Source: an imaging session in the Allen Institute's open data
# Hard to wake: somatostatin cells of visual cortex respond strongly to a film, but weakly and selectively to flashed pictures

For nineteen seconds, a mouse sat still while the same photograph flashed 25 times, and one inhibitory neuron in its visual cortex barely stirred. This was the cell's favourite picture. Then the eye jumped sideways, and the next two flashes raised the cell's fluorescence by 58% and 99%.

The episode captures much of what 17 somatostatin (Sst) interneurons did in this session. They rarely burst in front of a blank screen. Flashed pictures drove them weakly on average, and strong responses depended on the picture, the animal's alertness and, for a few cells, where the eye pointed. Yet a film shown at the end raised the same cells' signal about seven times as much. The strongest inhibition that these cells supply seems to be recruited by particular scenes.

## The cells and the experiment

Other work has established the outline of the circuit. Sst cells in the upper cortex inhibit the dendrites of pyramidal neurons, and pyramidal neurons excite them in return. Those excitatory synapses are unreliable for a single spike but strengthen greatly during a train (Pala and Petersen, 2015, in barrel cortex). In visual cortex, Sst cells pool input over a wide area and prefer large stimuli (Adesnik and colleagues, 2012). They also exchange inhibition with VIP interneurons (Millman and colleagues, 2020).

The cells described here lay 275 µm deep in the primary visual cortex of a five-month-old male mouse, head-fixed on a running disc. They carried the calcium indicator GCaMP6f and were imaged 31 times a second. The mouse had learned to report changes in a stream of pictures, but on this day it only watched, with no lick spout and no reward. The eight pictures, called A to H here, were still fairly new: it had trained on another set and had met these in just one earlier session.

For an hour, pictures appeared for 250 ms with 500 ms of grey between them. Each repeated until another replaced it, giving 357 changes, and 192 flashes were left out. Five minutes of grey came before and after, followed by ten showings of a 30-second film. The mouse moved during only 8% of the picture hour. A faint trace of screen light in the recording confirmed that the stimulus and imaging clocks agreed to within one frame.

Activity is given as percentage brightening over resting fluorescence, which includes a large background. A flash response is the rise from just before the flash to 150–400 ms after its onset. These values track firing but do not count spikes.

## 1. A film recruits the cells far better than flashes do

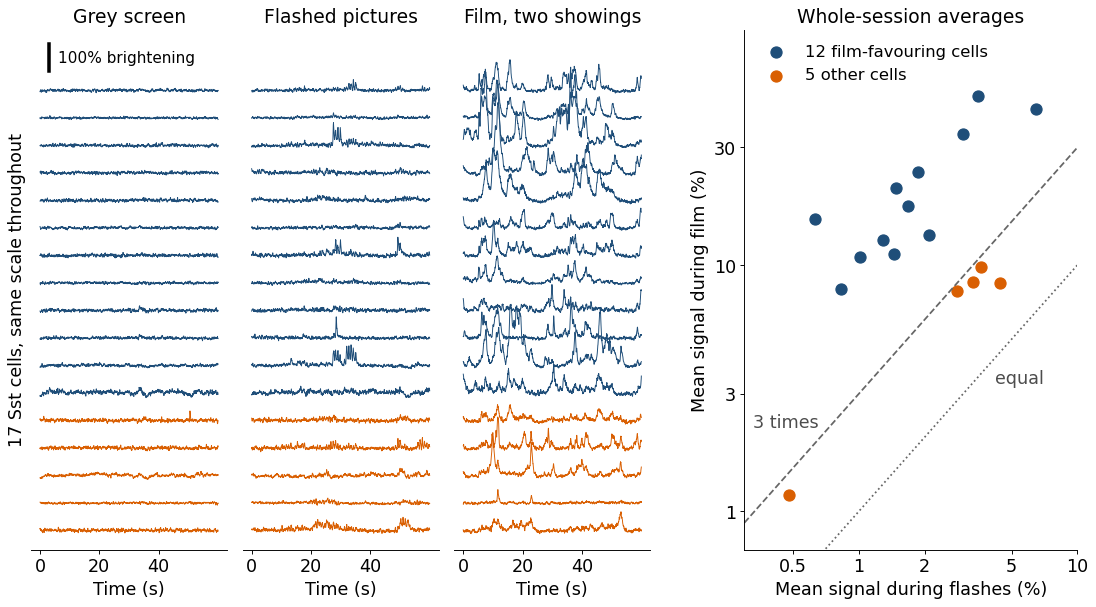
The traces show the same cells for one minute of each condition. Averaged over time, their signal was 2.4% during the picture hour and 17% during the film. The median cell's best moment in the film reached 73%, against 9.5% at the peak of its favourite picture. All 17 cells followed the film reproducibly, with a median correlation of 0.68 between single showings.

Pictures occupied only a third of the time, so a threefold advantage for the film would be unremarkable. Twelve cells went well beyond that, with advantages of 6 to 24 times. The other five gained only 1.9 to 2.8 times.

The mouse was more alert during the film, but this explains little. When it sat still with a similar pupil size, the comparison was 2.8% against 19%. Generously subtracting the glow of surrounding axons and dendrites left the gap intact. That glow itself favoured the film more than fivefold, so the effect does not depend on which cell bodies were picked out. Some cells slowly dimmed while others brightened, probably as the focus drifted, so the exact ratio is uncertain: other estimates of the resting level give four- to tenfold.

The film did not simply switch the cells on. Individual cells peaked in different scenes, and for about four seconds near its end the population fell back to its grey-screen level while the film kept playing.

One plausible mechanism is the strengthening excitatory synapse. A continuous moving scene can keep pyramidal cells firing long enough for their input to build, whereas a quarter-second flash ends early. But the film also came last and contains many more views than eight pictures do, and the indicator exaggerates sustained firing. The newness of the pictures could contribute too, since Sst cells in layer 4 respond less to new stimuli than to familiar ones (Hayden and colleagues, 2021). This session cannot separate these causes.

## 2. Weak responses are nonetheless selective

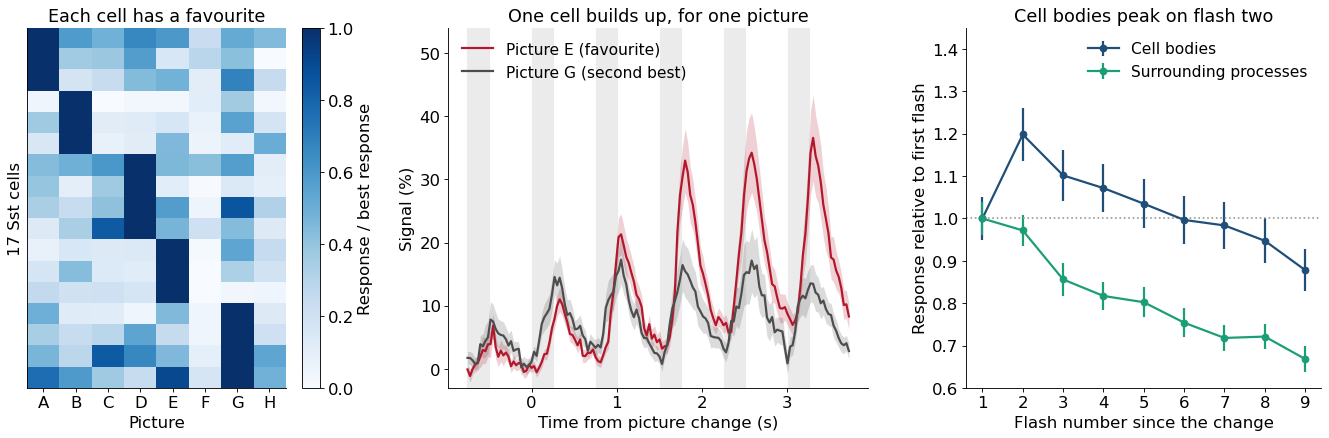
All 17 cells distinguished among the pictures (left panel). A favourite identified in one half of the hour evoked, in the other half, a median 3.7 times the response to the remaining pictures. Fifteen cells kept the same favourite in both halves, and the mean response did not fade, at 3.0% early and 3.3% late. Five of the eight pictures were some cell's favourite. Picture F was nearly ignored and evoked a sixth as much activity as picture B.

A single flash carried enough information in these few cells to identify the picture 52% of the time on held-out trials, where guessing gives 12.5%.

Position in the cortex mattered, especially for the film. Cells closer together than a quarter of the imaged field had film responses correlated at 0.56, against 0.24 for cells more than half the field apart. Removing the shared glow reduced these to 0.45 and 0.18. The corresponding trend for picture preferences was weaker and no longer significant after that removal. The two closest cells, almost touching, preferred different pictures.

A likely explanation is that neighbours look at the same part of the screen, and so share the film's large events, while each draws on its own sample of pyramidal cells. An indiscriminate average of local activity would not give adjacent cells different favourites.

## 3. A few degrees of gaze can switch a cell on or off

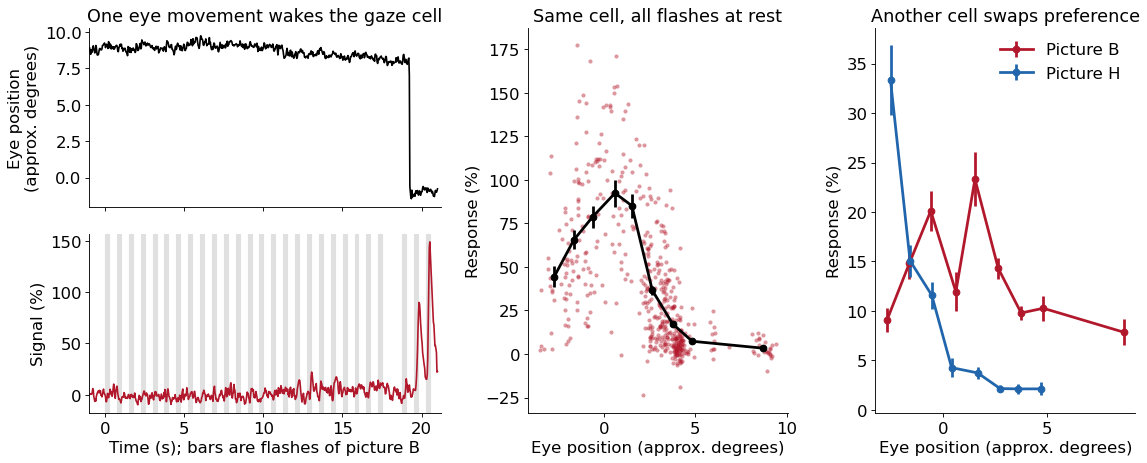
The cell from the opening episode, the gaze cell, was the strongest picture responder in the field. Its responses to picture B looked erratic until they were set against the horizontal position of the eye. Near the best position they averaged 85%. With the eye displaced to one side by roughly four degrees or more, they averaged 10%. Displacement to the other side also weakened them. The angles are estimated from the size of the eye and could be out by twofold.

Arousal is the obvious rival, because the eye tended to drift as the pupil narrowed. At similar pupil sizes, however, the contrast remained 90% against 11%. Eye position predicted 45% of this cell's response variance in held-out runs of the picture, while pupil size predicted at most 5%. In twelve cases the eye jumped between consecutive flashes of the picture, and the response generally rose or fell according to whether the eye moved towards or away from the best position (rank correlation 0.70).

Gaze could even reverse a preference (right panel). With the eye at one end of its range, another cell responded to picture H with 24% and to picture B with 11%. Towards the other end, the values were 2.6% and 12%. A general change in excitability cannot easily produce such a reversal.

Eye position clearly added to the prediction from pupil size in three of the 17 cells. All three favoured picture B and lay on the same side of the field. In the rest its effect was small or undetectable. The simplest reading is that eye movements slide features of the picture across the receptive fields of a cell's inputs. That is surprising for a class known for pooling over wide areas. My guess is that a few strong inputs make some Sst cells sensitive to fine spatial detail. Receptive fields were not mapped, so this remains untested.

## 4. The second flash beats the first

Many visual neurons respond most when a picture changes and then adapt. On average, these Sst cell bodies responded most one flash later (right panel of the second figure). Their mean response rose from 3.2% at the change to 3.9% on the first repeat, a gain of about 20% (p < 0.0001). It then declined to 2.8% by the ninth flash. Twelve cells shared the initial rise, which appeared for five of the eight pictures. A gain of 12% remained without the two cells with the largest build-up.

One cell was extreme (middle panel). Over the first four flashes of its favourite picture, it gave 7%, 14%, 20% and 23% while the pupil stayed constant, later settling near 14%. Its second-best picture produced 11%, 11%, 12% and 11%. If leftover calcium were merely making the indicator more sensitive, the second picture should have built up too, since it started from a larger response. The growth therefore seems to belong to a particular input.

Build-up was not universal. Among 41 well-driven combinations of cell and picture, five grew significantly by the third to fifth flash and three shrank. The surrounding labelled processes showed no rise at all and lost a third of their response by the ninth flash. They may belong to other Sst cells that adapt, or they may report calcium differently from cell bodies.

The rise did not need a change of picture. After an omitted flash, the same picture evoked 2.9% on its return and 3.4% one flash later (p = 0.01). Facilitating input could produce both effects, although it would have to outlast the half-second gap. Alternatively, any break in the sequence might briefly recruit VIP cells that hold Sst cells back.

## 5. Responses are slow, and their timing depends on both cell and picture

Across the same 41 combinations, the signal reached half its height a median of 155 ms after picture onset. It peaked at 285 ms, just after the picture had gone, and fell by half within another 165 ms. These times include the lag of the indicator.

Half-rise times ranged from 80 to 230 ms and were reproducible across separate sets of trials (correlation 0.67). Cells differed even for the same picture. The gaze cell took about 205 ms to respond to picture B, while the other two cells that favoured it took 150–160 ms. But a cell had no fixed delay. The gaze cell needed only about 160 ms for picture G, and another cell took about 90 ms for picture A and 165 ms for picture D. These differences survived removal of the surrounding glow.

Inhibition from this population may thus arrive in a staggered order that changes with the scene. A picture that excites a cell's inputs later, or needs more facilitation to make it fire, would give a slower response. Calcium handling could differ between cells, but it cannot easily give one cell two speeds.

## 6. Arousal doubles the response, with one striking exception

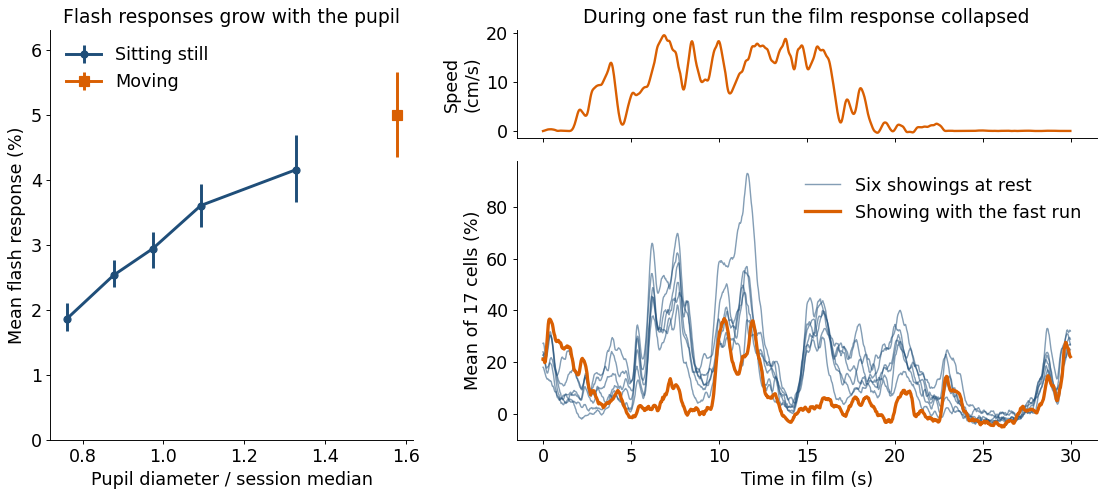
Even while the mouse sat still, its pupil widened and narrowed. From the smallest fifth of pupil sizes to the largest, the mean flash response climbed from 1.9% to 4.2%. Nearly every cell changed in this direction, and 14 tracked the pupil significantly. The relation held in both halves of the hour, after allowing for gaze, and when the brain was steadiest. Identification of the picture improved from 39% with the narrowest pupils to 57–59% with wider ones. During movement the response reached 5.0%.

Arousal therefore seems to amplify visual drive. This agrees with reports that locomotion enhances Sst activity during visual stimulation (Pakan and colleagues, 2016; Dipoppa and colleagues, 2018). Stronger pyramidal input and neuromodulation are plausible causes, and a wider pupil also admits more light. On the grey screen, movement added 1–2% to the signal, which could be extra firing or tissue motion.

One event went the other way. During the fourth showing of the film the mouse ran at about 10 cm/s for some 18 seconds. Population activity was 72% lower than in the same scenes at rest, with 16 cells falling and one rising by half. A loss of focus is unlikely, since the brightest cell dimmed by only 2%. Gaze may explain part of the drop, which was 47% at moments when the eye was near its usual horizontal position.

Three slower bouts during the film gave 0.6, 0.8 and 1.6 times the resting response, and fast running did not suppress the population's flash responses. VIP cells may have briefly gained the upper hand during that one run. A single event cannot establish this, but it shows that running did not always mean more Sst activity.

## 7. With nothing to see, the cells rarely burst

In more than nine minutes of grey screen, the whole population produced 18 calcium transients larger than 20%. Ten cells produced none. The rate was 0.1 per cell per minute, compared with 3.1 during flashes and 13 during the film. The small fluctuations that remained were only weakly shared, with a mean correlation between cells of about 0.1.

This need not mean silence. A 20% transient is twice the median cell's peak response to its favourite picture, and slow, steady firing would escape detection. In the barrel cortex of anaesthetised mice, Sst cells fire spontaneously about once a second (Pala and Petersen, 2015).

Omitted flashes were just as ineffective. No cell's signal rose when an expected picture failed to appear, and the population showed no rebound on the next flash. VIP cells are known to ramp up during such gaps when the pictures are familiar (Garrett and colleagues, 2020). These Sst cells showed no such anticipation, as expected if their bursts need visual excitation.

## 8. One corner of the field behaves differently

The five cells with little advantage for the film lay closer together than chance would predict (p = 0.003), in and beside a conspicuously bright thicket of labelled processes. They were otherwise a mixed group. They produced 14 of the 18 grey-screen transients, but ten came from a single cell. Another, the brightest in the field, responded weakly to everything.

The spontaneously active cell and one neighbour were broadly tuned, with a favourite picture only about twice as effective as the rest, although two weakly driven cells elsewhere were as broad. That neighbour was the only cell whose activity rose during the fast run. Both lost about three-quarters of their brightness above the thicket during the session, so their late signals are less secure.

This group was noticed after the fact and needs confirmation. Its members may simply view a part of the screen where the film was less effective, or they may include a different kind of interneuron. This mouse line also labels some fast-spiking cells, about 3% of labelled cells in the upper layers of visual cortex and 6–10% in most other places examined (Hu and colleagues, 2013). Calcium signals cannot settle whether any were present here.

## What this suggests about the circuit

These results come from 17 cells in one mouse on one day, and neither their inputs nor their targets were recorded. With no familiar pictures or active task for comparison, the session cannot say how much of the weak flash response reflects novelty or passive viewing.

It does show that a cell which looks nearly unresponsive for an hour can be vigorous and reliable minutes later, and that part of its apparent unreliability can be traced to the pupil and, in a few cells, the direction of gaze. My interpretation is that these Sst cells act as a feedback system that needs sustained excitation to work hard. On top of any steady inhibition of pyramidal dendrites, they would add little during blank periods, then supply strong, selective inhibition when the right input persists.

